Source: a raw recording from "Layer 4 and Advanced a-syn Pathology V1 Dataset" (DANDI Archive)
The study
Alpha-synuclein preformed fibrils, which seed Lewy-like aggregates, were injected into mouse primary visual cortex (V1), and neuronal calcium was imaged there in living mice months later. The file does not say whether this mouse got fibrils or was a control.

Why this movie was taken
It is one of many runs collected to follow layer 4 activity 3-6 months after injection; this one is at 6 months. The run is labelled DG, read as drifting gratings; stimulus times are not stored. Two-photon imaging of a Scnn1a-Cre:GCaMP8s mouse: GCaMP8s, mainly in layer 4 excitatory neurons, brightens when they fire and does not label aggregates. Left: fluorescence, fixed contrast. Right: same field, dF/F above each pixel's 30th percentile in this clip, 0% (black) to +67% (white); fine speckle is noise, embossed edges are tissue motion, dim pixels are damped. A 59.6 s excerpt (raw frames 729-1328 of 1500, 10 Hz), 4 averaged per frame (0.4 s), so fast events are blurred. Frames rigidly aligned (largest shift 4 px) and smoothed; bleaching not corrected. Spatial scale not recorded; the view may be rotated or mirrored. Not chosen for its content; may be uneventful.

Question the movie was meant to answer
Which cells, if any, change in calcium signal during the run, when, and are any changes shared between cells?

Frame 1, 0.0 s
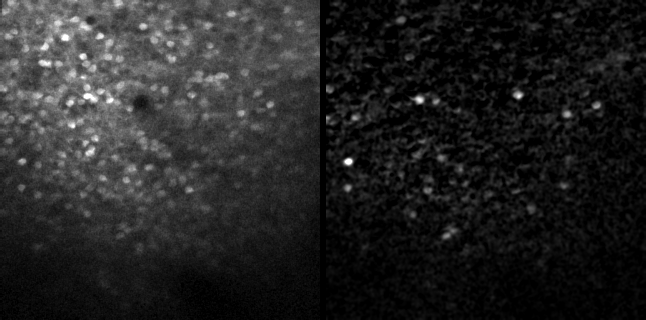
These are mostly layer 4 excitatory neurons of primary visual cortex, the main cortical target of visual input from the thalamus. When thalamic and neighbouring cortical synapses drive such a cell to spike, calcium enters through voltage-gated channels and binds GCaMP8s, which brightens, then fades over a fraction of a second or more as calcium is cleared. Drifting gratings, if shown here, should recruit cells according to their preferred orientation and direction, so different subsets would take turns. The study asks whether seeded alpha-synuclein pathology alters this activity; this mouse's treatment is unknown, and aggregates would not be visible.

At this moment the population is sparsely active. Hundreds of somata express the sensor, but only about a dozen scattered cells stand clearly above their own baseline, a few strongly. Many of the brightest somata in the fluorescence view show little dF/F, so their brightness probably reflects sensor level or resting calcium rather than current firing. The active cells lie among quiet neighbours, with no field-wide rise in neuropil, which argues against a synchronous event. One frame cannot say whether they are rising or decaying. The round dark gap among the somata is probably a blood vessel; the dim side may reflect weaker expression or poorer optical access.

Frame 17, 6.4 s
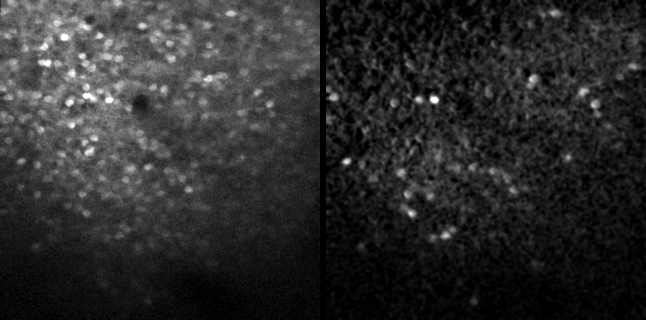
The active subset of layer 4 neurons turns over while the population stays sparse. Of two neighbouring cells near the vessel, one is strongly active until about 4.0 s, sags by 5.2 s and partly recovers by 6.0 s. The other is only moderately active and weakest at 4.8 s, then jumps by 5.2 s, reaches the top of the display range by 5.6 s and is the stronger at 6.4 s. Two of the initially bright cells on the vessel's far side lose more than half their signal within 1.2 s, so they were probably decaying after spiking, while a third there strengthens to a peak at 1.6 s. A cell at the field's edge stays bright throughout, only weakening late, which suggests repeated firing rather than one slow decay.

Several separated cells beyond the vessel brighten at 4.8 s, just before that second neighbour jumps. Shared input, perhaps a new grating, could recruit them all, but without stimulus times spontaneous or behaviour-related activity is equally possible. The diffuse signal rises at 2.8-3.6 s and again from 6.0 s. Embossed texture at 3.2 s is mostly motion, but it clears by 3.6 s while the diffuse signal stays high, so neuropil activity probably contributes.

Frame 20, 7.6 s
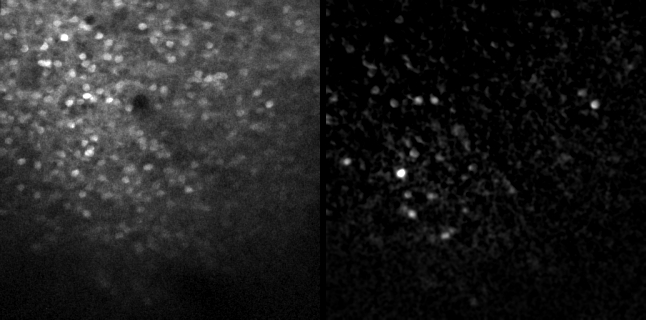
A different layer 4 neuron now dominates. The cell below the vessel-side pair is already moderately active at 6.0-6.4 s, jumps by 6.8 s and stays at the top of the display range through 7.6 s. This fits a spike burst with a fast calcium rise, then continued firing or slow clearance; its raw fluorescence more than doubles over baseline at 6.8-7.6 s. A few nearby cells brighten with it at 6.8 s but soon fade, so any shared drive was brief, and motion in that frame may exaggerate it.

Meanwhile, the stronger of the pair declines steadily until it roughly matches its partner, as expected when firing slows and calcium is cleared. On the vessel's far side, the cell that had peaked early and then weakened rebrightens to a second peak at 6.8 s and is still clear at 7.6 s, which suggests new spiking, while the cells that rose at 4.8 s fade.

The diffuse signal persists at 6.8 s, then collapses by 7.6 s. Neuropil quieting could explain this, but so could a small focus shift.

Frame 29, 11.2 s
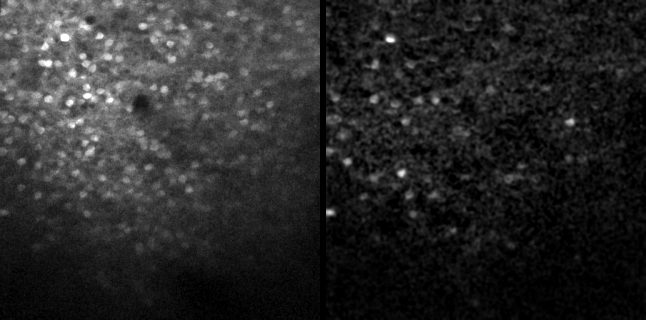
The dominant layer 4 neuron below the vessel-side pair keeps its calcium high while other cells take turns. Its raw fluorescence falls from about 110% above baseline to 70% by 8.4 s, climbs back to about 93% by 9.2 s and only then declines, to about 60% at 11.2 s. That second rise means it fired again, so slow clearance of one burst cannot explain the sustained signal.

Around it, a peripheral cell brightens at 8.4-8.8 s and fades over the next 1-2 s, while one at the field's edge is bright by 9.6 s and stays so. One of the vessel-side pair regains strength to a second peak around 10.0-10.4 s. On the vessel's far side, the previously active cell fades by about 8.8 s, and a different neuron lights up at 10.4 s. One of the brightest resting somata starts at 10.0 s and is strongly active by 10.4 s, so high baseline does not mean silence.

These near-coincident onsets in distant cells accompany a diffuse rise at 10.4-11.2 s. Earlier diffuse rises peaked near 3 and 7 s, so the interval is about 4 s each time. Repeating visual drive is plausible, as is a focus shift for the diffuse part.

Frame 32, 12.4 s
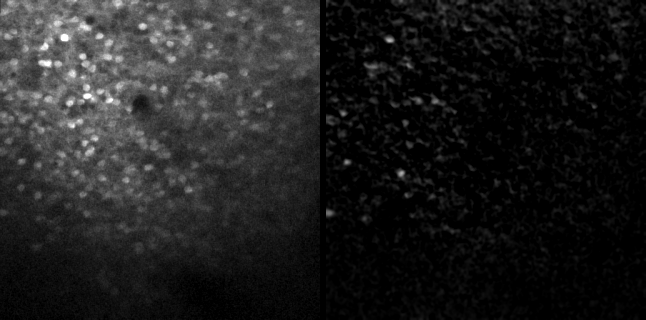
The layer 4 population quiets: cells that were active at 11.2 s lose calcium signal and no new neuron clearly takes over. The likeliest explanation is that synaptic drive has weakened, so firing slows and calcium is cleared. The neuron beyond the vessel drops sharply by 11.6 s and is almost at baseline by 12.0 s. The high-baseline soma declines more gradually but is still active at 12.4 s, as does the long-dominant cell below the vessel-side pair, ending its sustained high signal. The edge cell also fades. By contrast, the pair beside the vessel holds a moderate signal through 12.0 s before weakening. These unequal time courses suggest some cells keep firing longer than others.

The diffuse signal falls abruptly by 11.6 s, together with several weakly active cells. That could mean shared input ended, perhaps at a grating's offset, but a small focus shift could also contribute. The streaky texture at 12.4 s is motion, so the faint spots there are not convincing new activity.

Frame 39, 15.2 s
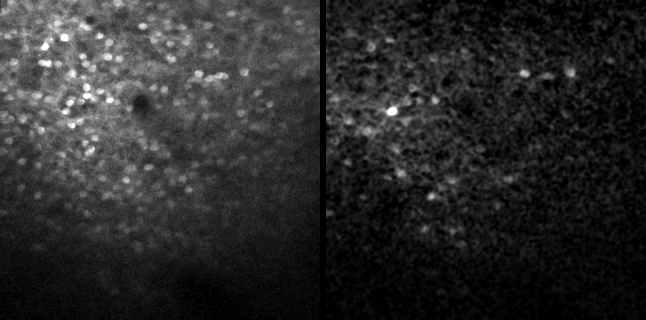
The lull proves brief: layer 4 is recruited again, one subset after another. A neuron faintly active at 12.8 s is strong by 13.2 s and has lost about half its signal by 14.4 s. Because it outlasts the motion texture at 13.2 s, it probably did spike; a companion that fades by 13.6 s is less certain.

By 14.4 s a second set is active: a cell well beyond the vessel, which peaks around 14.8 s, one below the vessel that weakens by 15.2 s, and one on the vessel's opposite side. That last neuron climbs step by step from 14.0 s and reaches the top of the display range at 15.2 s, as expected if successive spikes add calcium faster than it is cleared. A second far-side cell is clear by 14.8-15.2 s.

The diffuse signal also climbs to a peak at 15.2 s, after peaks near 3, 7 and 11 s. Such even spacing is hard to get from chance focus shifts or spontaneous behaviour and suggests a repeating visual drive. The formerly dominant cell stays weakly active, suggesting low-rate firing.

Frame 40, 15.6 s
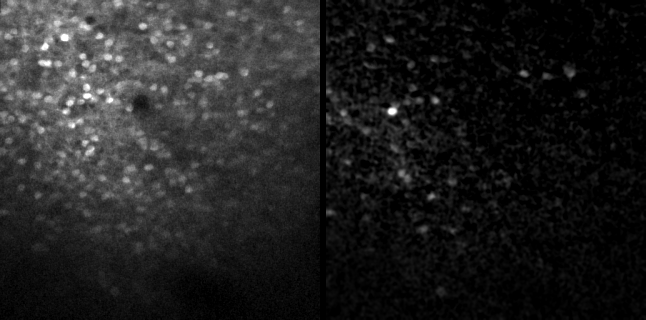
Layer 4 activity narrows to one strongly active neuron as the broader recruitment recedes. The cell that reached the top of the display range at 15.2 s stays there at 15.6 s, so its calcium remains high. Continued firing or slow clearance would both fit, and clipping hides whether it is still rising or already falling.

The two far-side neurons weaken together but remain above baseline, and the cell below the vessel keeps fading. These declines suggest reduced spiking with residual calcium still being cleared. A small cell between the dominant neuron and the vessel loses little of its moderate signal, so the cells are not all falling in step. Farther below, an active soma persists and its immediate neighbour now stands out faintly, possibly weak new firing.

The diffuse signal drops sharply within this single step, most clearly on the far side. The tissue barely moves sideways over the step, and the drop comes 4 s after the abrupt fall at 11.6 s, which itself came about 4 s after the one near 7.6 s. Shared drive ending on a regular schedule, probably at the close of a stimulus, is therefore the likelier cause, although a small depth shift cannot be excluded.

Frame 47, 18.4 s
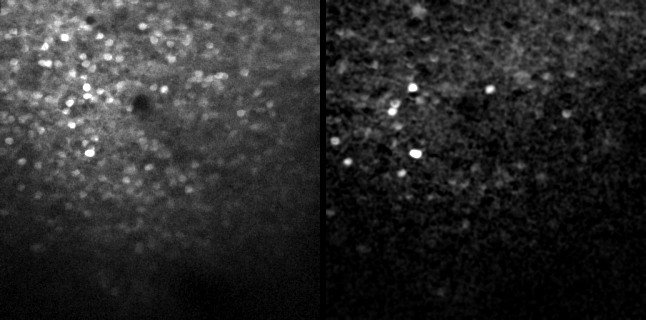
Layer 4 recruits a new, partly overlapping set of neurons, and several of them hold high calcium. The previously dominant cell fades through 16.4 s, then rebrightens by 16.8 s, so it probably resumed firing. Its earlier fall makes slow clearance alone a poor explanation for the sustained signals seen now.

On the same side of the vessel, another neuron goes from faint at 16.0 s to the top of the display range by 16.8 s and stays there, while one nearer the field's edge builds more gradually. A high-baseline soma is strongly active by 17.2 s and a neuron just beyond the vessel by 17.6 s. Two cells that brightened at 16.8 s have largely faded by 18.0-18.4 s. A far-side neuron and a peripheral cell become clear only at 18.4 s, and the dominant cell's immediate neighbour, weakly active since 16.8 s, strengthens then.

The onsets are staggered, and the first strong ones precede the diffuse rise at 17.6-18.4 s, so a focus shift cannot easily explain them. Shared visual or behavioural drive is plausible, with cells responding at different latencies.

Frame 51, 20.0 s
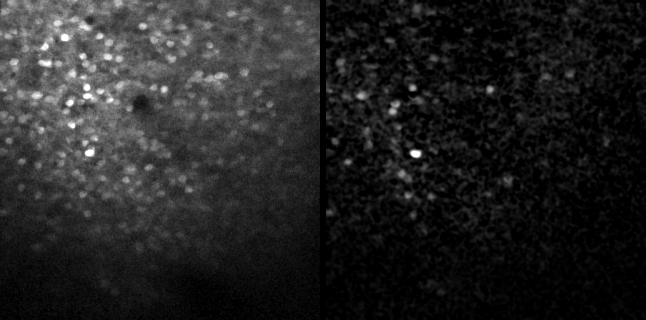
Layer 4 firing is waning in most of the recruited cells, although one neuron on their side of the vessel stays at the top of the display range throughout, so its calcium remains high. The high-baseline soma declines stepwise after 18.8 s. The cell just beyond the vessel largely holds until 19.6 s, then dims, and the far-side neuron that appeared at 18.4 s has mostly faded by 19.2 s. Two adjoining neurons instead strengthen toward equality by 19.2 s before fading together, which could reflect shared input.

Recruitment continues briefly during this decline. A far-side cell below the vessel brightens as a ring at 18.8 s, as expected for sensor in cytoplasm around a darker nucleus, and fades after 19.2 s. Two others appear at 19.2 s; the one nearer the field's edge persists.

The diffuse signal falls by more than half at 19.6 s, before several strong somata dim most. This fall comes 4 s after the one at 15.6 s and 8 s after the one at 11.6 s, so shared drive probably ended on a regular schedule while somatic calcium still cleared.

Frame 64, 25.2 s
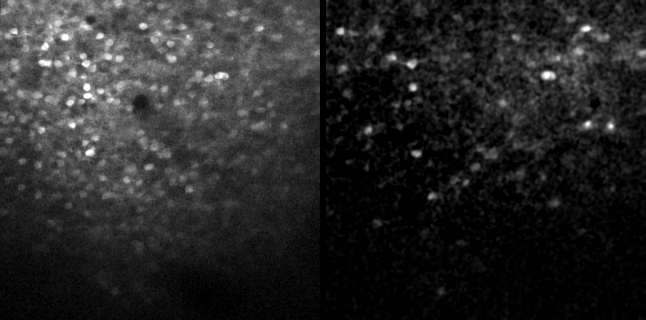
Layer 4 activity passes between neurons rather than rising as one population. The neuron sustained through the last decline stays near the top of the display range until 23.2 s, with its raw signal dipping at 19.6 s and recovering by 20.4 s, then weakens to a moderate level by 25.2 s. Repeated firing fits that course. Meanwhile, a high-baseline soma on the same side of the vessel jumps to the top of the range within one step at 22.0 s, holds there until 24.4 s, then declines. A peripheral cell is bright only around 21.2-22.8 s, and one nearer the field's corner takes over by 23.2 s.

Beyond the vessel, two close neighbours trade places: one is active at 22.0-23.6 s, while the other builds slowly and then jumps to saturation at 24.8 s. Different stimulus preferences could explain this.

The far-side brightening begins at 24.8 s with one strong soma and the diffuse signal, and two more somata join at 25.2 s, while the opposite side stays quiet. The field is steady sideways across these steps, so regional shared drive is a better explanation than movement. A quiet soma against brighter neuropil would also look like the nearby dark spot, though a local focus change cannot be excluded.

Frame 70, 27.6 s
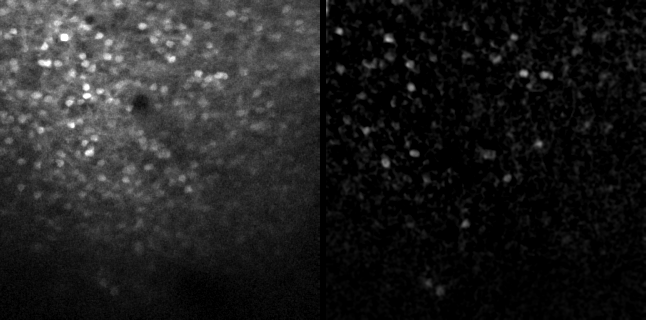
Layer 4 activity shifts to another subset of neurons, then wanes. Beyond the vessel, the saturated neuron holds until about 26.0 s and then weakens, while a close neighbour appears by 26.8 s, strengthens at 27.2 s and is already declining at 27.6 s. Two separated far-side cells fade gradually over about 1.6 s, consistent with calcium clearance after spiking. They outlast the nearby dark spot, which is gone by 26.4 s, so tissue movement alone probably does not explain their signal.

Across the vessel, the neuron that had been sustained at 16.8-23.2 s climbs again from its moderate level to near the top of the display range at 26.0-26.4 s, so it resumed firing. Several cells below the vessel become clear at 26.4-26.8 s. These staggered onsets overlap a widespread diffuse rise, so shared drive is plausible, with cells responding at different latencies. The diffuse signal falls at 27.2 s and most somata dim by 27.6 s, 8 s after the similar fall at 19.6 s, which fits a drive that ends on the same roughly 4 s schedule. One high-baseline soma that appears at 26.8 s outlasts the general decline.

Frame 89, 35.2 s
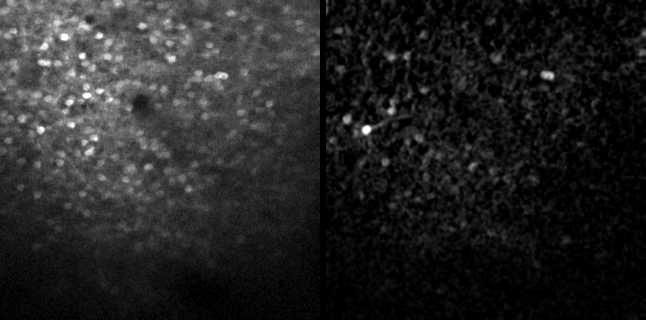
A layer 4 neuron twice fires strongly enough for its calcium signal to show in a process as well as its soma. The cell, on the high-baseline side of the vessel, peaks at 30.4 s, is near baseline by 32.8 s, returns moderately at 34.0 s and is saturated at 34.8-35.2 s. A thin process continuous with it is faint at 30.4 s and clearest at 34.8-35.2 s. It is probably a dendrite, with back-propagating spikes or synaptic input opening calcium channels along it. Its reappearance with the second somatic peak makes a chance focus shift less likely. An adjacent soma rises first, from 29.2 s, is the stronger at 30.0 s and has faded by the second peak, so close neighbours are again recruited separately.

Layer 4 is quiet at 28.0-28.8 s, then several cells on both sides of the vessel brighten from 29.2 s with a diffuse rise and decline, consistent with brief shared drive. The low at 32.4-33.2 s carries motion streaks, but similar streaks were present while cells were active at 32.0 s, so quieting is probably real. Beyond the vessel, one of two close neighbours surges by 34.0 s and stays bright while the other fades. The band at the field's edge at 34.0 s could be neuropil or motion.

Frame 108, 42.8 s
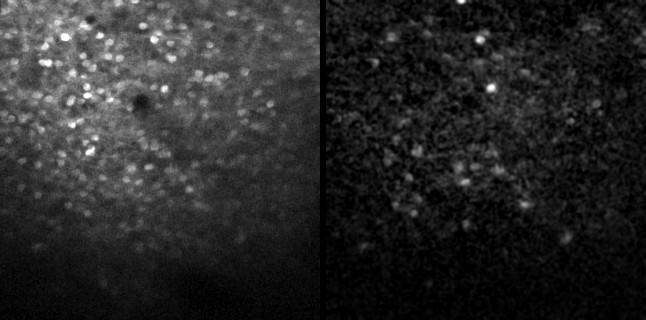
Layer 4 firing falls to a low at about 36.8 s, flickers through single cells, then a new subset is recruited across the field. The neuron that lit its process is still bright at 36.4 s, faint by 37.2 s and gone by 39.2 s, as expected once spiking slows. Its process is already lost at 36.4 s. Thin dendrites can clear calcium faster than somata, but the diffuse signal collapses too, so a focus shift could also hide it.

By 37.6 s a neuron beyond the vessel reaches the top of the display range. It decays to 39.2 s, rebrightens briefly at 39.6 s and fades again, so it probably fired a second time. A far-side neuron near the border peaks at 38.0 s and fades over 2 s. A cell closer to the vessel takes over by 41.6 s and is stronger at 42.8 s, as is a high-baseline soma above it, which peaks at 42.0 s. An edge cell is saturated from 41.6 s.

A cluster below the vessel, led by one soma at 40.8 s, also brightens but then dims while those cells stay high. Shared visual or behavioural drive is plausible; the diffuse rise may be neuropil or focus, but these opposing time courses argue against focus alone.

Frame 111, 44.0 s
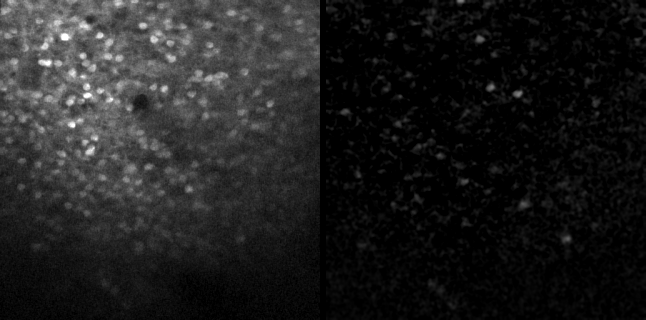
The recruited layer 4 subset quiets, with one late exception. As firing slows, calcium is probably being cleared at different rates or from different peaks. The saturated edge cell drops to little more than half its displayed signal by 43.2 s and then fades slowly, while the high-baseline soma declines steadily. The neuron nearer the vessel is still strong at 43.6 s and then drops by 44.0 s, so its firing probably lasted longer. Most of the cluster below the vessel has faded by 43.6 s, leaving one clear soma that is weak by 44.0 s. Two more peripheral somata below the vessel keep a modest signal.

Against this decline, a neighbour of the vessel-side neuron, the same cell that reached the top of the display range at 37.6 s, reappears at 43.6 s and holds, slightly outshining it at 44.0 s. This is probably new firing, again in separate turns, though a focus shift could have helped bring the cell into view.

The diffuse signal falls stepwise to near black. Ending shared drive fits, but focus change could deepen the drop.

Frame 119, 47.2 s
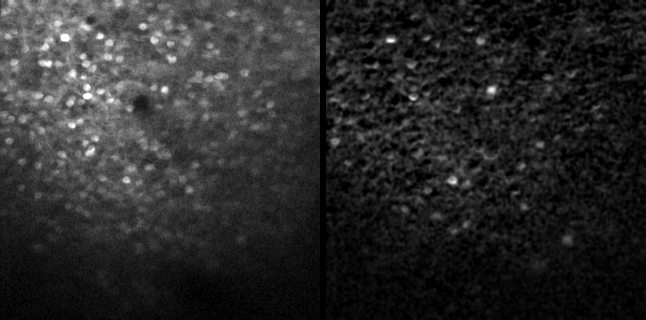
Layer 4 falls to its quietest point around 44.4 s, then separate neurons are recruited again, most likely as synaptic drive returns. The vessel-side neuron regains signal by 45.2 s and stays strong through 47.2 s, suggesting renewed, sustained firing, while the neighbour that had just outshone it fades.

Several distant cells brighten with it by 45.2 s: two adjacent cells below the vessel and others toward the field's edge. One of the adjacent two strengthens through 46.0 s while its companion fades. By 46.8 s it has weakened and a third, very close soma becomes the brighter, so local activity again passes between neighbours. Most of the edge cells have faded by then, though another appears there at 46.8 s.

Shared visual or behavioural drive could have started this together. The diffuse signal is low at 45.6-46.0 s while these somata stay active, which argues against focus alone. At 47.2 s strong motion texture makes the flattened bright signal in a high-baseline soma uncertain.

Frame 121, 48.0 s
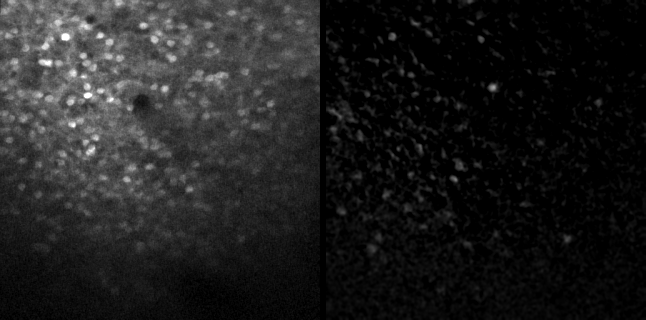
Layer 4 quiets again, most likely because synaptic drive falls and the active neurons clear their calcium. The vessel-side neuron, strong since 45.2 s, weakens stepwise but remains the clearest active cell at 48.0 s, so it may still be firing at a lower rate. The soma that took over below the vessel falls somewhat more steeply, to a weak signal, and a peripheral cell beyond it also fades. Its close neighbour, which had led at 46.0 s, keeps a faint signal as a soft ring at 47.6 s and fades only slightly by 48.0 s. This could be continued weak firing, but a focus change could also make it clearer.

The high-baseline soma loses its flattened brightness by 47.6 s, leaving a weak, round signal, so motion probably exaggerated it at 47.2 s without explaining all of it.

The diffuse signal drops to near black, which fits fading neuropil activity. However, the motion texture keeps changing direction, so tissue or focus movement probably deepens the apparent quieting.

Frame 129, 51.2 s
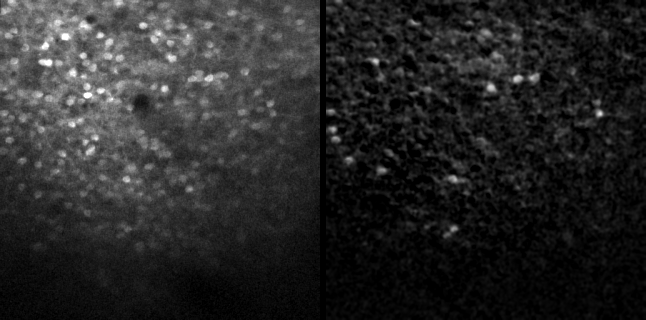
Layer 4 reaches another field-wide low at about 49.2 s, then is recruited again in steps, probably as shared synaptic drive returns. Almost every cell is near baseline at the low. An edge neuron that is clear at 48.4 s and again at 49.6 s also dims then, so a small focus or brightness change may deepen the quieting.

The vessel-side neuron and two adjoining cells on the high-baseline side resume together at 49.6 s and strengthen at 50.0 s, which suggests renewed firing. One of the adjoining cells soon weakens while the other stays active, so their inputs or spiking differ. By 50.8 s a neuron at the opposite edge and separate cells below the vessel are active. Two near neighbours of the vessel-side neuron become strong only at 51.2 s.

The first somata precede most of the diffuse rise at 50.8-51.2 s, so focus alone is a poor explanation. The rise peaks at 51.2 s, a whole number of roughly 4 s cycles after the peaks at 11.2, 15.2, 19.2 and 47.2 s. Such clock-like timing favours repeated visual stimulation over behaviour as the shared drive, although stimulus times are not available. Embossed texture makes fainter cells uncertain.

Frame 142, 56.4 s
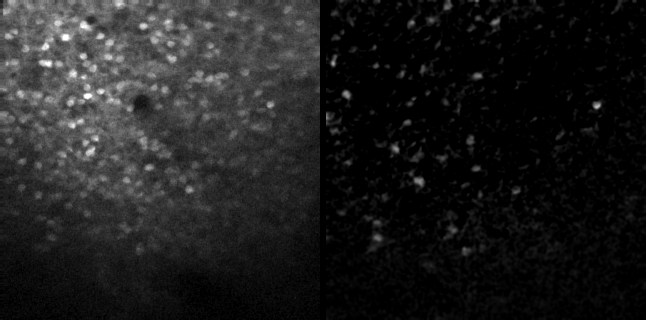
Layer 4 activity passes to new neurons twice, then the field quiets amid tissue movement. The vessel-side neuron and its two near neighbours weaken together by 52.0-52.4 s, as expected when spiking slows and calcium is cleared; they flicker again with the next recruitment and are near baseline by 54.8 s. A different peripheral cell on the high-baseline side reaches the top of the display range by 53.2 s, alongside a high-baseline soma and several cells below the vessel; both bright cells have faded markedly by 54.8 s. The accompanying diffuse rise fits brief shared drive.

At the opposite edge, a neuron saturates at 54.8-55.6 s right beside the cell active at 51.2 s, so close neighbours again fire separately. It remains visible at 56.4 s, despite the diffuse collapse.

Two adjoining peripheral somata below the vessel also take turns: one is active from 53.2 to 54.4 s, and the other rises at 54.8 s and peaks at 55.2 s as the first weakens. Motion texture leaves some doubt about both. Movement also exaggerates the final field-wide darkening, but its timing, about 4 s after the low at 52.4 s, suggests that part of it is neural quieting.

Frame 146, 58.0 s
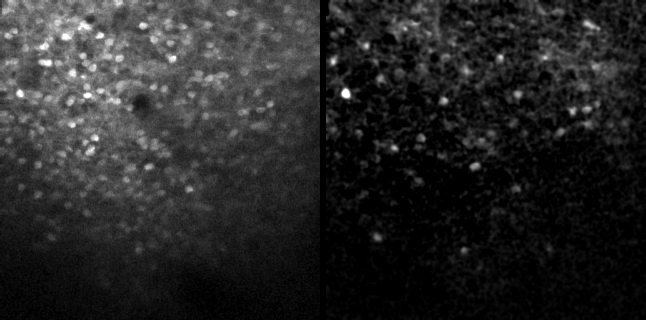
Layer 4 emerges from the lull with another staggered recruitment, probably as synaptic drive returns. A neuron at the field's edge on the high-baseline side, modest at 56.4-56.8 s, strengthens by 57.2 s and reaches the top of the display range at 58.0 s. Its raw fluorescence rises too, so added spiking is a better explanation than motion.

At the opposite edge, the neuron that saturated earlier fades to a faint signal by 58.0 s, as expected during calcium clearance, while two close neighbours become brighter than it. A cell below the vessel strengthens by 56.8 s and holds, whereas a more peripheral one peaks around then and declines. Of the two adjoining peripheral somata, only one remains clear.

The diffuse signal begins rising beyond the vessel at 57.6 s and spreads by 58.0 s, after the first somata. Shared visual or behavioural drive is plausible, but its unevenness across the field could also reflect tissue tilt or a focus shift.

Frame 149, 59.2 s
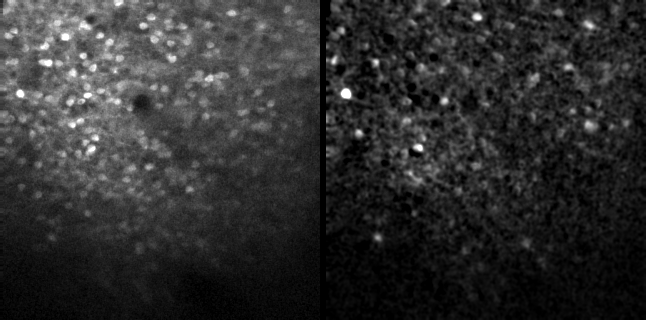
Layer 4 ends the clip still passing activity between neurons, probably under continuing synaptic drive. The edge neuron on the high-baseline side stays at the top of the display range, with raw fluorescence on a plateau nearly 120% above baseline, so its calcium remains high, while a nearby peripheral cell brightens by 58.8 s and remains active. Beyond the vessel, one soma fades by 58.4 s and another by 58.8 s, as expected when spiking slows and calcium is cleared. At the opposite edge, the two close neighbours that had taken over weaken by 58.8 s, while a third beside them strengthens. A vessel-adjacent cell peaks at 58.8 s as the soma below the vessel declines, so these cells do not share one time course.

A distant neuron near the field's border starts weakly at 58.8 s and is strong at 59.2 s, probably new firing. The bright soma with a dark crescent below the vessel was already brightening at 58.8 s, so it probably fired, although displacement exaggerates it at 59.2 s. Diffuse signal spreads across the vessel and below it. Several somata look dark from 58.0 s onward; quiet cells would stand out this way against more active neuropil, though a small focus change cannot be excluded.

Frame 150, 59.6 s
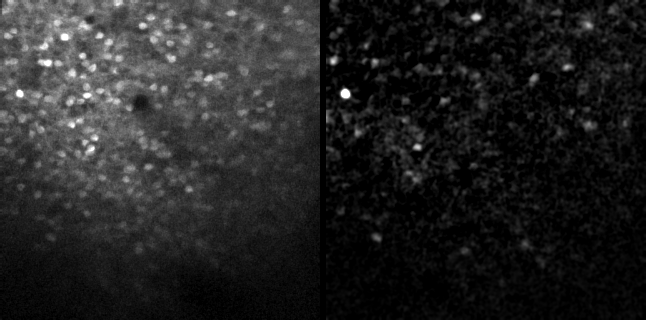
Layer 4 activity contracts to a few neurons in the last step, probably as brief drive ends, though tissue settling back into place also contributes. The edge neuron on the high-baseline side stays at the top of the display range while the diffuse signal collapses, so its calcium remains high independently of the field-wide change. The neuron near the field's border that lit up at 59.2 s also keeps most of its signal, supporting real firing, and a peripheral soma below the vessel persists. The vessel-adjacent cell drops, as spiking slows or the tissue shifts.

The soma below the vessel loses most of its dark crescent but keeps a weaker, compact signal, so displacement exaggerated it without explaining all of it. Most of the dark somata become less distinct as the diffuse signal falls, as expected if they were quiet cells against brighter neuropil.

The diffuse fall comes 4 s after the clip's rhythm would place the previous one, like those at 11.6, 15.6, 19.6 and 47.6 s. Across the clip, sparse subsets take turns on a shared cycle of about 4 s, but neighbouring cells often follow different time courses within it.

